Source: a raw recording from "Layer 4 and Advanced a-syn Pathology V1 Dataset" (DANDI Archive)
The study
Alpha-synuclein preformed fibrils, which seed Lewy-like aggregates, were injected into mouse primary visual cortex (V1), and neuronal calcium was imaged there in vivo months later. The collection covers layer 4 (Scnn1a-Cre:GCaMP8s mice, 3-6 months) and advanced pathology (Thy1-jRGECO1a mice, 11-13 months).

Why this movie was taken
It is one of many recordings made to follow V1 activity, here a spontaneous run 13 months after injection in a live Thy1-jRGECO1a mouse. The file does not say whether this mouse received fibrils or was a control. Two-photon imaging shows jRGECO1a, a red calcium indicator in excitatory neurons that brightens when they fire; it does not label aggregates. Left: fluorescence, fixed contrast. Right: same field, dF/F above each pixel's 30th percentile in this clip, 0% (black) to +18% (white); fine speckle is noise and embossed edges are tissue motion. The clip is an excerpt (raw frames 444-1043 of 3000, 10 Hz), four averaged per frame, so 150 frames 0.4 s apart, 0-59.6 s. Frames were rigidly aligned (largest shift 5 px) and smoothed in time and space, which blurs brief events; bleaching was not corrected. Scale and depth are not given; the picture may be rotated or mirrored.

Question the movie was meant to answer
What spontaneous calcium activity, if any, occurs in this field over the minute, where and when, and how does it differ from noise, motion or slow brightness drift?

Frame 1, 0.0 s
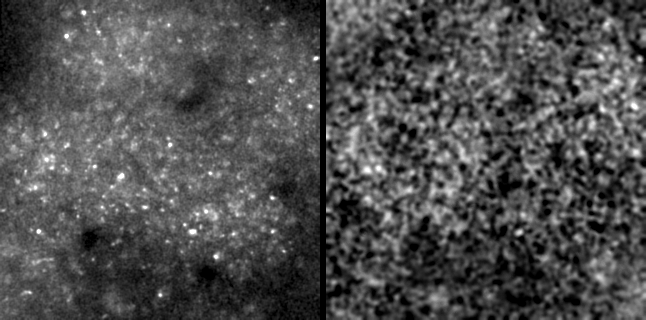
The tissue is the visual cortex of a living mouse, where excitatory neurons carrying jRGECO1a are embedded in a dense neuropil of dendrites and axons. When such a neuron fires, voltage-gated channels admit calcium, the indicator brightens within tens of milliseconds, and the signal fades as calcium is pumped out. In young Thy1-jRGECO1a mice it loses half its height in only about 0.11–0.18 s after the last response peak [PMC6181368], so a glow lasting well over a second would suggest continued firing. Without a visual stimulus, recurrent and thalamic input and the animal's arousal state still drive firing. The study asks whether long-standing alpha-synuclein pathology changes this activity, but this mouse's treatment is unknown and aggregates are unlabelled.

Baseline fluorescence comes mostly from hazy neuropil, with few recognisable cell bodies. Dark gaps are probably blood vessels or unlabelled somata. The compact bright puncta may be indicator trapped in lysosomes, known in these mice [PMC6181368], or age-related lipofuscin; brightness alone does not make them active.

At this moment no cell body shows a convincing transient. The dF/F map is mostly fine speckle. Its brightest spots, including a pair on the left side of the field, lie on or near static puncta, where slight tissue movement could mimic calcium. A faint oblique streak in the upper right could be an active neurite, but only a rise and decay over later frames would support that.

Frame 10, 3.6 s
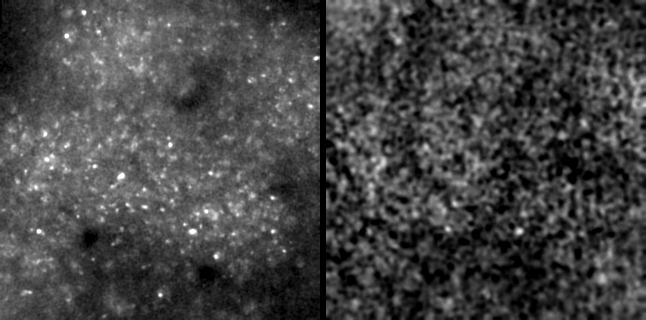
One small structure toward the lower right of the field fires. Its signal is already rising at 0.8 s, peaks at 1.2 s about a fifth above its surroundings, and has lost most of that by 2.0 s. It does not then fall silent: a weaker, broader glow returns at the same place, peaks at 2.8 s and lingers to 3.6 s. A fast rise and fall fits calcium entering during a short burst and being cleared, and the lingering glow suggests that some firing continues. The structure sits in dim neuropil with no bright punctum beneath it, and the tissue is nearly still at 1.2 s, so movement is a poor explanation. The compact, roughly soma-sized glow could be a cell body lying out of focus. A thin beaded line reaching from it toward the upper field at 1.2–1.6 s may be one of its dendrites, although static puncta lie along that path.

A weaker pair left of centre brightens at the same time, but puncta nearby leave it uncertain.

In contrast, the spot on the large bright punctum below centre stays raised throughout, which suggests small displacement or slow drift rather than a discrete transient. The earlier oblique streak and left-hand pair had faded by 0.8 s; with no rise seen, they remain unproven. The neuropil shows no clear synchronous population event.

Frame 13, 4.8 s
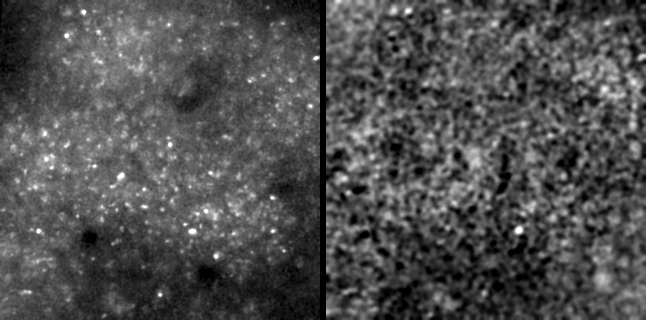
The lower-right structure keeps the weak glow left from its earlier firing and begins to brighten again by 4.8 s; no other neuron produces a clear calcium transient, and the tissue itself probably shifts slightly. By 4.4 s, signal appears over static puncta near the upper left edge, with dark spots beside neighbouring puncta. Gains and losses paired like this fit a small lateral or focal movement, perhaps from breathing or a change in posture. The signal on the large punctum below centre also strengthens from 3.6 s and stays high, which still favours displacement or drift over a spike's rise and decay.

A narrow dark streak right of centre deepens from 4.0 to 4.8 s. It may be a capillary or a neurite leaving the focal plane; a drop in calcium is a less likely cause.

Beside it, a faint soma-sized patch brightens slightly at 4.0–4.4 s, and the neuropil at upper right is also a little brighter by 4.8 s. Either could be weak activity, from an out-of-focus cell or from local axons and dendrites, but the accompanying motion leaves both unproven.

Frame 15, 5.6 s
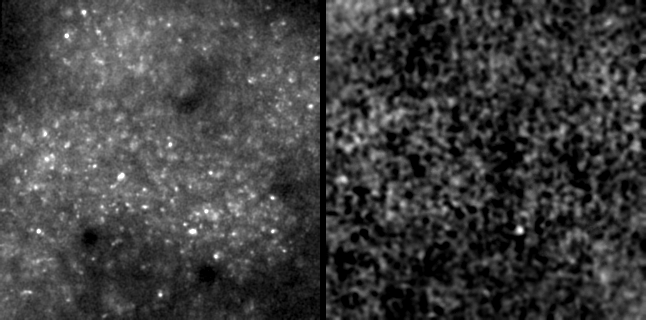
The lower-right structure probably fires a short burst. Its soft, soma-sized glow, at the same place as the 1.2 s transient, grows from 4.8 to 5.2 s and drops by half by 5.6 s. It falls several times further than the neuropil around it, so the general dimming does not explain its fall. Repeated brightening at one spot without a bright punctum fits a single out-of-focus cell.

The neuropil dims together across much of the field, mostly between 5.2 and 5.6 s, while the left side and upper left corner keep more signal. Calcium clearing from axons and dendrites could contribute, but the fixed puncta as a group dim by about the same 2%. That points to something acting on all the light, such as a small focal shift or more blood absorbing it. The raised signals on the upper-left puncta and the dark spots beside them fade at the same time, so the tissue is probably settling back. The faint patch right of centre has dispersed too, with no distinct transient. The large punctum below centre stays raised, so its signal still does not look like spiking.

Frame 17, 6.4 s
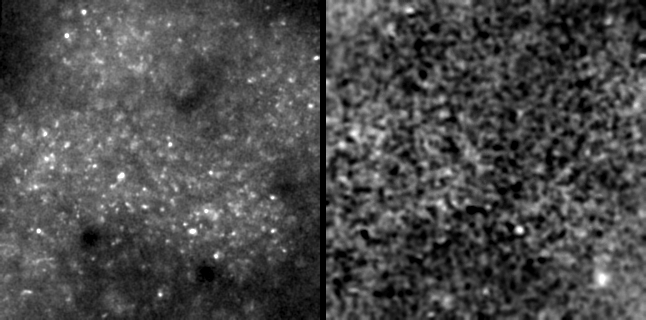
The cell or local cluster of neurites toward the lower right fires again, more strongly. The soft patch that was weakening at 5.6 s stays faint at 6.0 s, then brightens sharply by 6.4 s to about a fifth above its surroundings. A rise within one 0.4 s step fits calcium entering during a spike or short burst. The patch lies in dim neuropil without a bright punctum beneath it, so displacement is a weaker explanation. It is the same place that brightened at 1.2, 2.8 and 5.2 s, so one structure is firing repeatedly at intervals of roughly one to two seconds. Its round, soma-like outline favours an out-of-focus cell body, although a dendrite or axon bundle remains possible, and the decay has yet to be seen.

The neuropil also regains some signal, most clearly left of centre and around the active patch. This could be weak shared input, but signal returns to an upper-left punctum and a dark streak forms beside puncta near centre, so tissue movement probably contributes. The large punctum below centre stays raised, still unlike spiking.

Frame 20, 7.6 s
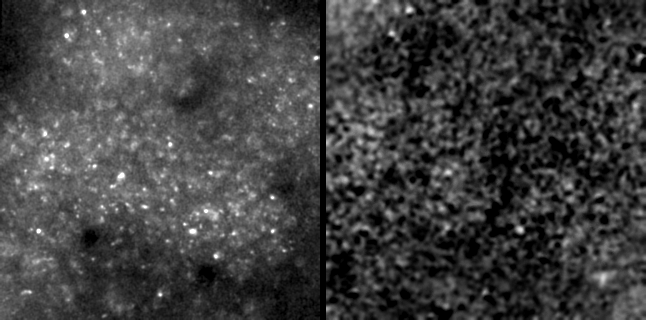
The active structure toward the lower right reaches the highest peak of its calcium transient and begins to decay. Its signal peaks at 6.8 s, about 28% above its quiet level, has lost a third by 7.2 s and is a little under half by 7.6 s. Calcium enters within about 0.4 s, but the fall is slower than the 0.11–0.18 s half-decay reported for this indicator in Thy1 lines [PMC6181368]. The cell therefore probably keeps firing at a falling rate; slower clearance in an old mouse is another possibility, and frame averaging adds a little. This is now the best-supported event so far. As it fades, the remaining signal is wider and T-shaped, which suggests dendrites leaving a cell body or branching neurites, although noise could distort so weak a shape.

The neuropil dims broadly by 7.6 s, and a dark streak right of centre returns, possibly a vessel or a focal shift. Fixed puncta dim by a similar fraction, so much of this is probably optical rather than falling calcium. The patch was fading far faster than its surroundings. The large punctum below centre weakens only at 7.6 s with the general dimming, so movement or drift remains likelier than spiking there. A faint rounded patch in the lower right corner is too weak to call.

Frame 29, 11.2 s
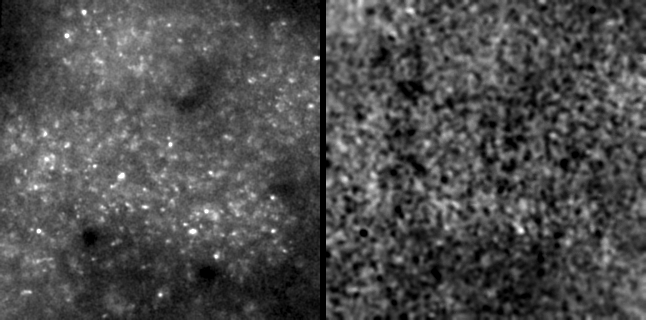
The neuropil brightens broadly by 11.2 s, through the upper field, both sides and a band across the middle, while much of the lower field stays dim. Axons and dendrites sharing a rise in input, perhaps with arousal, could do this. That reading is stronger here than before, because from 10.0 s the neuropil rises by almost 2% while the fixed puncta as a group hardly change; a simple change in overall brightness should raise both. Some movement is still present: the large punctum below centre regains signal while a static punctum toward the lower left turns dark. In the weaker brightening at 8.8 s, by contrast, that large punctum and the other puncta rise with the neuropil, and the signal is lost again by 9.6–10.0 s, which favours a shift in focus or position over spiking and argues against the steady drift considered earlier.

The active structure toward the lower right finishes its decay, with a trace at 8.0 s and nothing distinct by 9.2 s, and it does not clearly fire again. The rounded patch in the corner beyond it becomes diffuse by 8.8 s and is lost by 9.6 s; without a clear onset, it remains unproven. No other cell shows a convincing transient.

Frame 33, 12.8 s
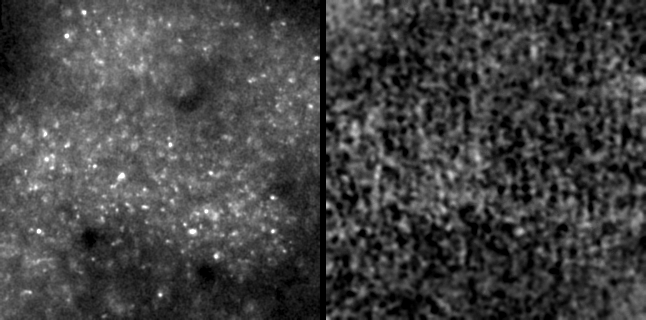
The cell toward the lower right is probably active again, weakly. Its signal rises through 11.6 s, peaks at 12.0 s about 13% above its quiet level, and is nearly gone by 12.8 s. This is about half its earlier peak, so fewer spikes are likely. A second glow just above it, along the path of the possible dendrite, is the sharper spot at 11.6–12.0 s, but it overlies small static puncta and is less secure.

A soft, roughly soma-sized patch just left of the field's centre also brightens at 12.0 s and fades by 12.8 s, at the place where a faint patch appeared at 4.4 s. No large static punctum lies beneath it, but its rise is no larger than many noise fluctuations across the field, so firing there is unproven.

The neuropil loses its 11.2 s brightening by 12.4–12.8 s. The large punctum below centre fades with it and the upper-left dark spot disperses, so movement probably contributes. A narrow vertical streak on the left at 12.8 s runs along a striped motion or sampling texture and is not convincing neurite activity.

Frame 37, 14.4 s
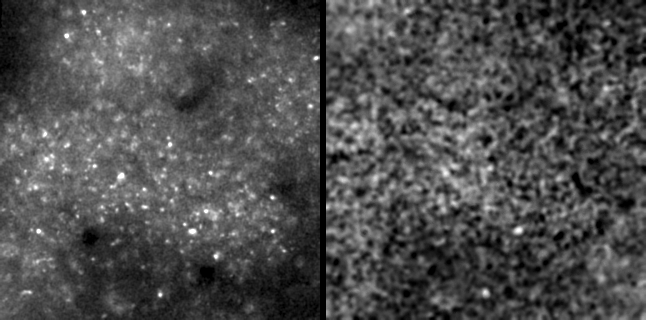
A cell or neurite cluster toward the lower right probably fires again, at or near the structure active at 6.4 s. A small patch appears there at 13.2 s, peaks at 13.6 s, and is reduced to a diffuse remnant by 14.0 s. This fits calcium entry during a short burst followed by clearance. It fades while the neuropil elsewhere holds or gains signal, so general dimming does not explain the fall.

The neuropil on the left and around the centre brightens gradually from 13.6 to 14.4 s. Shared input to local axons and dendrites could contribute, but the tissue also seems to shift. The dark vessel-like gap above centre changes outline by 14.4 s, the dark streak right of centre returns, and a static punctum near the bottom gains signal. The large punctum below centre brightens from 13.2 s and stays high, again unlike spiking. A patch at left, visible at 13.2 s, becomes a narrow streak near puncta without a clean decay, so it remains unproven.

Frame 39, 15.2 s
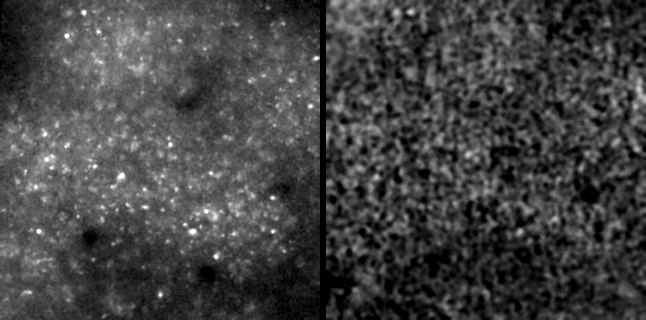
The neuropil loses its recent brightening over about 0.8 s, most clearly on the left and around the centre, with no cell body firing distinctly. Calcium clearing from axons and dendrites after weak shared input could contribute, but a return of the tissue toward an earlier position or focus explains more of what changes. The large punctum below centre and the static punctum near the bottom both shrink at 14.8 s and are nearly lost by 15.2 s, while a pair of puncta near the upper left edge gains signal. Opposite changes in structures unlikely to spike point to movement, so the 13.6–14.4 s brightening was probably partly motion too.

The dark streak right of centre becomes a rounder gap, as a vessel or unlabelled soma crossing the focal plane might. The neuropil at the far right edge brightens by 14.8 s and stays up, but edge displacement could do this. The structure toward the lower right that fired at 13.6 s stays quiet.

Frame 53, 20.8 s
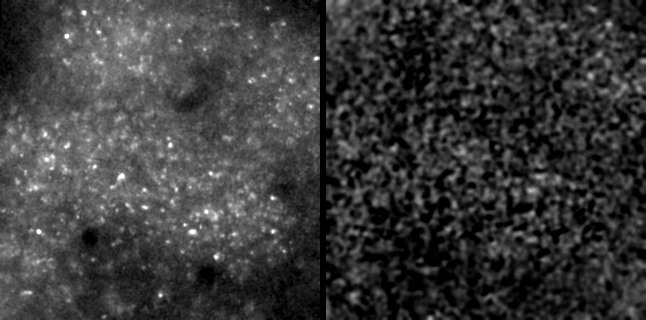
No cell body fires convincingly over these five seconds; the clearest change is a brief, shared rise in the neuropil. By 20.0 s it brightens in broad patches around the centre and toward the lower right, then loses most of that signal by 20.8 s. The large punctum below centre, which stood out at 16.0–17.2 s, stays inconspicuous during this rise. Because the two no longer rise together, weak input to local axons and dendrites becomes somewhat more plausible than in earlier brightenings.

Movement still contributes to the fall: at 20.8 s the dark gap above centre looks broader and a punctum near the right edge is dimmer, as a small focal shift would produce. The signal left right of centre forms short horizontal streaks, more like motion during scanning than a firing soma.

A compact spot below and left of centre at 17.2 s is absent by 18.0 s. A brief burst could explain it, but it is too isolated to call. The lower-right structure that fired earlier shows no distinct new transient.

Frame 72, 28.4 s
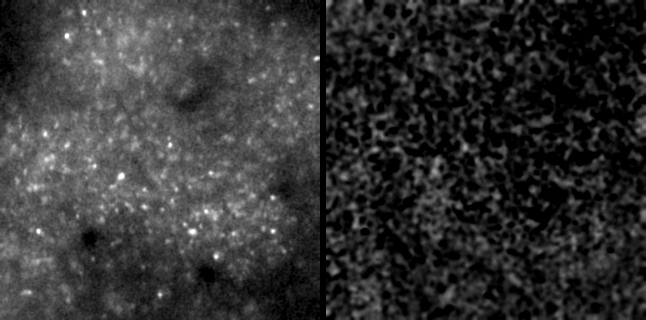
The tissue most likely moves or shifts focus by 28.4 s, and no neuron fires convincingly in this interval. Fine puncta that were crisp at 27.2 s become blurred and weaker from 27.6 s, and the neuropil darkens strongly in the upper right while the lower field keeps more signal. At 28.0–28.4 s the puncta lose about 7% of their contrast while total fluorescence changes by only about 1%. Calcium clearance alone should not blur static puncta, so an abrupt displacement, perhaps from the animal moving, explains this better than a fall in activity.

Before that, the neuropil around the centre brightens in a broad band at 22.0 s, becomes more even, and reaches its highest level of the interval at 24.0–24.4 s before falling by 25.2 s; a rise at 26.0 s is smaller. These changes are about 1–2% and have no cellular focus. Weak shared input to axons and dendrites could contribute. However, the large punctum below centre stands out at 24.0 s and again at 26.0–27.2 s and is lost at 28.4 s, so motion or focus remains entangled with these changes.

A soft patch left of centre at 28.4 s lies near a bright punctum and coincides with the blur, so it is not evidence of firing. The lower-right structure shows no clear new transient.

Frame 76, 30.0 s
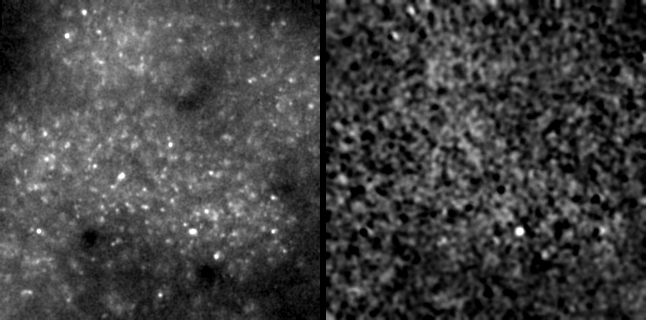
The neuropil recovers from its dip and brightens broadly, but no single neuron fires distinctly. Signal is lowest at 28.8 s, climbs at 29.6 s and is strongest at 30.0 s, mainly from the upper middle of the field through the area left of centre, while the bottom stays dim.

Tissue movement starts the change and accounts for much of it. The large punctum below centre, lost at 28.4–28.8 s, reappears abruptly at 29.2 s while the neuropil is still dark, and puncta near the upper left edge gain signal by 29.6 s. Fine puncta regain their contrast in step with the neuropil's rise, as the tissue returns toward its earlier focus.

However, by 30.0 s the neuropil is about 1% brighter than at 26.0 s although the puncta are no sharper than then. Real calcium entry into axons and dendrites could supply this overshoot, if the animal moved and became aroused. In mouse V1, running raises excitatory activity mainly during visual stimulation and less in darkness [PMC5030095], so without a stimulus a weak effect would be expected. The lower-right structure that fired earlier stays quiet.

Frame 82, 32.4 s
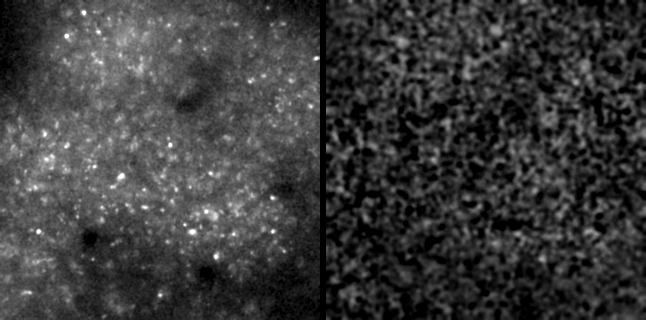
The neuropil loses its broad brightening gradually, and no cell body fires convincingly. Signal remains high in the upper field at 30.4–30.8 s while the lower field dims, then the upper field fades too and is mostly low by 32.4 s. Calcium clearing from axons and dendrites as shared input wanes could produce this decline over roughly two seconds. Fine puncta stay fairly crisp throughout, unlike at 28.4 s, so gross defocus is a weaker explanation here.

The tissue probably also settles, however: the large punctum below centre shrinks from 30.4 s and is lost by 32.4 s, and a neighbouring static punctum stands out briefly at 32.0 s. Slow relaxation after the earlier movement could therefore account for part of the neuropil change.

Faint, roughly soma-sized patches near the top edge and right of centre at 32.4 s could be out-of-focus cells beginning to fire, but they barely exceed the speckle and their decay is unseen. The lower-right structure stays quiet.

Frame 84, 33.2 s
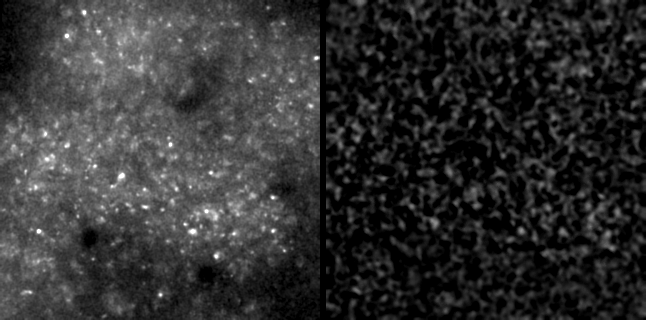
The neuropil sinks toward its resting level, and no cell body or neurite fires distinctly. The remaining signal in the upper field falls in two steps, at 32.8 s and again at 33.2 s, leaving mostly speckle with slightly more signal around and below the centre and toward the lower right. Calcium clearing from axons and dendrites after the brightening at 30 s would produce such a fading tail, but a small focal change could add to it. The puncta mostly stay in place, although the dark gap above centre loses some of its internal detail and a few puncta on the right weaken by 33.2 s.

The faint patches near the top edge and right of centre do not develop into transients. Both are weaker at 32.8 s and lost by 33.2 s, fading along with the neuropil around them, so uneven neuropil signal or noise is likelier than firing cells. The large punctum below centre and the lower-right structure stay quiet.

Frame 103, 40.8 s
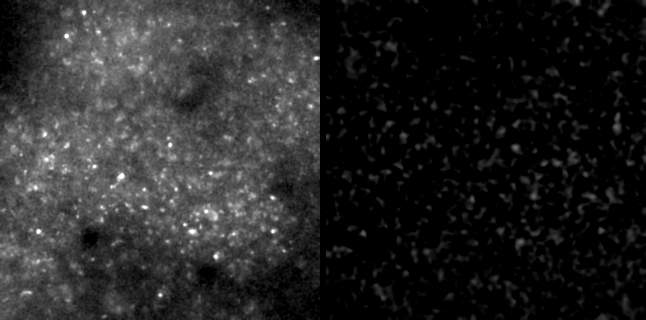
No neuron fires convincingly over these seven seconds; the neuropil rises weakly and then falls to one of its lowest levels so far. The signal lifts across most of the field at 34.4 s and is lower by 35.6 s, as a small shared input to axons and dendrites could produce. It has no cellular focus, however, so a slight focal change would look similar. Upper-field neuropil brightens faintly again at 38.4 s and has lost this by 39.6 s.

The last drop comes between 39.6 and 40.4 s and takes about 1.5% off the whole field. By 40.8 s the upper field is nearly silent in dF/F, while the lower right keeps scattered signal. The tissue stays in register through it, so sideways movement is not the cause. Neuropil and fixed puncta dim by about the same fraction, which fits a slight change of focus or more blood absorbing light at least as well as calcium falling in axons and dendrites. Uncorrected bleaching may add a slow decline, but not so abrupt a step.

A small spot below and left of centre at 38.4 s lies near a static punctum, so it is not secure firing. The lower-right structure shows no clear new transient.

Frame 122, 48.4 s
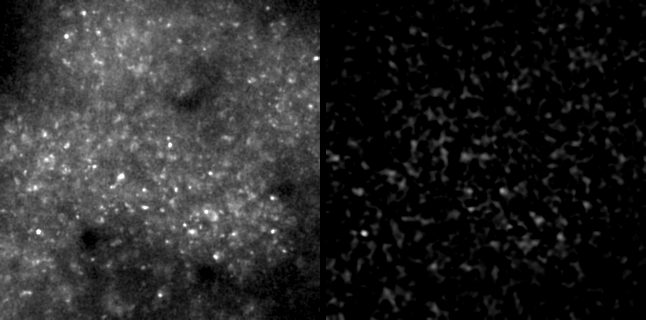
No neuron fires convincingly in this interval; the neuropil fluctuates weakly around a low level. Its signal recovers from the 40.8 s trough, first mainly on the right at 42.0 s, then across most of the field at 43.2 s, and falls by 44.8 s. At 46.0 s it rises again around the centre, left and lower field while the upper right stays dark, and this too has faded by 47.2 s. Small shared inputs to axons and dendrites could do this, but so could a slight tilt or shift of focus.

A static punctum at the lower left gains signal from 44.8 s and stands out most at 48.4 s. Another just right of centre also brightens at 48.4 s. Sustained or punctum-locked gains like these favour displacement over spiking.

A compact spot right of centre at 43.2 s has no bright punctum directly beneath it and is gone by 44.8 s, so a brief burst in a neurite is possible but unproven. Faint lower-right patches at 48.4 s barely exceed speckle.

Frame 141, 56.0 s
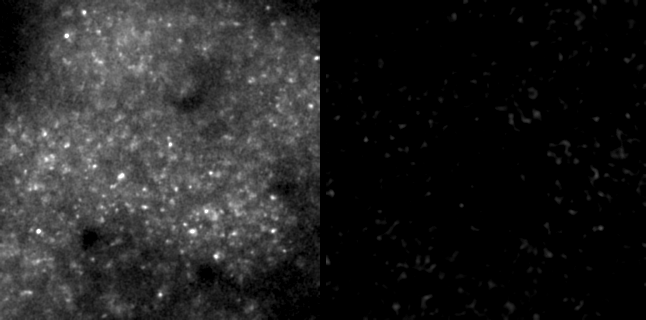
No neuron fires convincingly here, and the tissue probably shifts through the focal plane as the neuropil falls to its lowest level in the frames so far. The neuropil dims at 50.8 s, recovers by 52.0 s and holds signal in the upper field and right side at 53.6 s. By 54.8 s the upper field has faded while the lower field brightens, and by 56.0 s nearly all of it is silent. Shared input to axons and dendrites, then calcium clearance, could contribute. However, the signal moves from upper to lower field without a cellular focus as fine puncta soften, and by 56.0 s a faint dark gap has appeared below the one above centre, which favours tilt or defocus.

The lower-left static punctum weakens at 50.8 s, is strongest at 52.0 s, shrinks to a thin edge by 53.6–54.8 s and is gone at 56.0 s. An edge-like remnant fits a displaced static structure better than spiking. The lower-right structure stays quiet.

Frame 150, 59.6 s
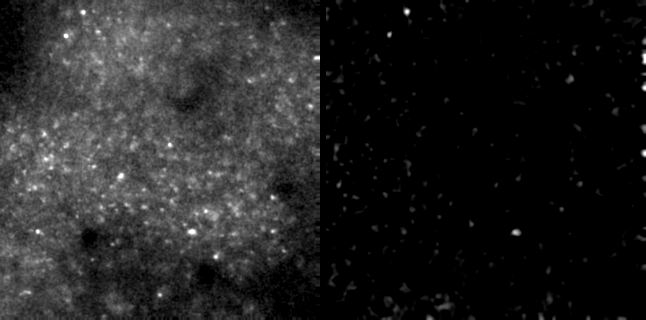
The neuropil makes one last weak recovery and falls silent again, and the tissue then shifts sideways without any neuron firing convincingly. Signal returns around the centre and lower field at 56.8 s, extends through the upper field at 57.2 s, lingers mainly at upper right at 57.6 s and is nearly gone by 58.4 s. Weak shared input to axons and dendrites could do this, but a changing tilt or focus is as likely.

At 58.8–59.2 s puncta throughout the field smear in one direction as the tissue moves. The upper-left pair of static puncta and several spots along the right edge brighten while the neuropil stays dark, and the large punctum below centre joins them at 59.6 s. Such gains in scattered puncta and at the field edge fit displacement, not spiking. A small upper-right spot also lies on a punctum.

Over the minute, the lower-right structure remains the best evidence of firing: it brightened at the same place at 1.2, 2.8, 5.2 and 6.8 s and again, more weakly, at 13.6 s and probably 12.0 s, then stayed silent. This sparse activity cannot be attributed to pathology, because the mouse's treatment is unknown.

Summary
Excitatory neurons in this cortex report firing through jRGECO1a, which brightens as calcium enters during spikes and fades as calcium is cleared. Most of the fluorescence comes from neuropil, with few recognisable somata. One soma-sized structure toward the lower right fires repeatedly in the first 14 s. It peaks at 1.2, 2.8, 5.2 and 6.8 s, the largest about 28% above its quiet level, and stays slightly raised between peaks until about 9 s. It peaks again, more weakly, at 13.6 s and probably at 12.0 s. As the 6.8 s transient fades, the remnant is T-shaped. After about 15 s this structure is silent, and no other cell fires convincingly at any time; a patch left of centre at 12.0 s is within noise.

The neuropil rises and falls by 1–3%, notably around 11.6, 20.0 and 30.0 s. In most of these changes the fixed puncta brighten and dim with it, so focus, movement or blood absorption probably contributes. Movement is clearest in the blur at 28.0–28.4 s and the smearing at 58.8–59.2 s. The field also loses about 10% of its fluorescence over the minute. The fixed puncta fade by nearly as much, so bleaching or slow focal drift explains this better than falling activity.

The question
The movie answers this partly. It shows sparse activity: one lower-right structure with at least five transients between 1 and 14 s. Apart from gains on puncta during movement in the last seconds, these are the largest soma-sized signals in the field, at 6–8 times the noise, whereas dark fluctuations never exceed 5 times. They recur at one spot without a bright punctum, and at 1.2 and 13.6 s the tissue is nearly still. Motion instead changes static puncta and edges, often in opposite directions, as at 4.4, 15.2 and 59.6 s. Slow drift appears as field-wide darkening between 0.0, 33.2 and 59.6 s. Another spontaneous run from the same mouse shows many bright, firing somata, so the indicator can report strong activity in this animal and the quiet here is not simply sensor failure, although that run may cover another field. Neuropil fluctuations remain unresolved. Smoothing may hide brief spikes, and nothing here can be attributed to pathology.

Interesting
1. The lower-right structure fires in a cluster of bursts and then stops. Its round glow and T-shaped remnant suggest an out-of-focus cell body with dendrites. Its slow fall after 6.8 s, compared with a half-decay of 0.11–0.18 s in young Thy1-jRGECO1a mice [PMC6181368], suggests continued spiking or slower calcium clearance. Confidence is high for activity, moderate for a soma, low for the cause of the slow fall. Unsmoothed traces across all 3000 frames, plus volumetric imaging, would test this.

2. The neuropil brightens around 10.0–11.6 s while the fixed puncta hardly change, and more weakly so at 20.0 s. Input shared by fine processes could explain it; in mouse V1, neuropil fluctuations are coherent over at least 200 µm [PMC5519560]. Confidence is low, because axial shifts of several microns occur in behaving mice and alter the brightness of small structures [PMC7318612]. Pupil and locomotion recordings, with a calcium-insensitive reference fluorophore, could separate the causes.

3. Bright puncta are abundant, and most persist throughout without spike-like transients. They could be lysosomes holding indicator, as reported in these mice [PMC6181368], or lipofuscin in ageing tissue. Confidence is high that most are static, low about their identity. Spectral or lifetime imaging, LAMP1 staining and unlabelled age-matched mice would distinguish these; phospho-synuclein staining in fibril and control groups would test any link to pathology.

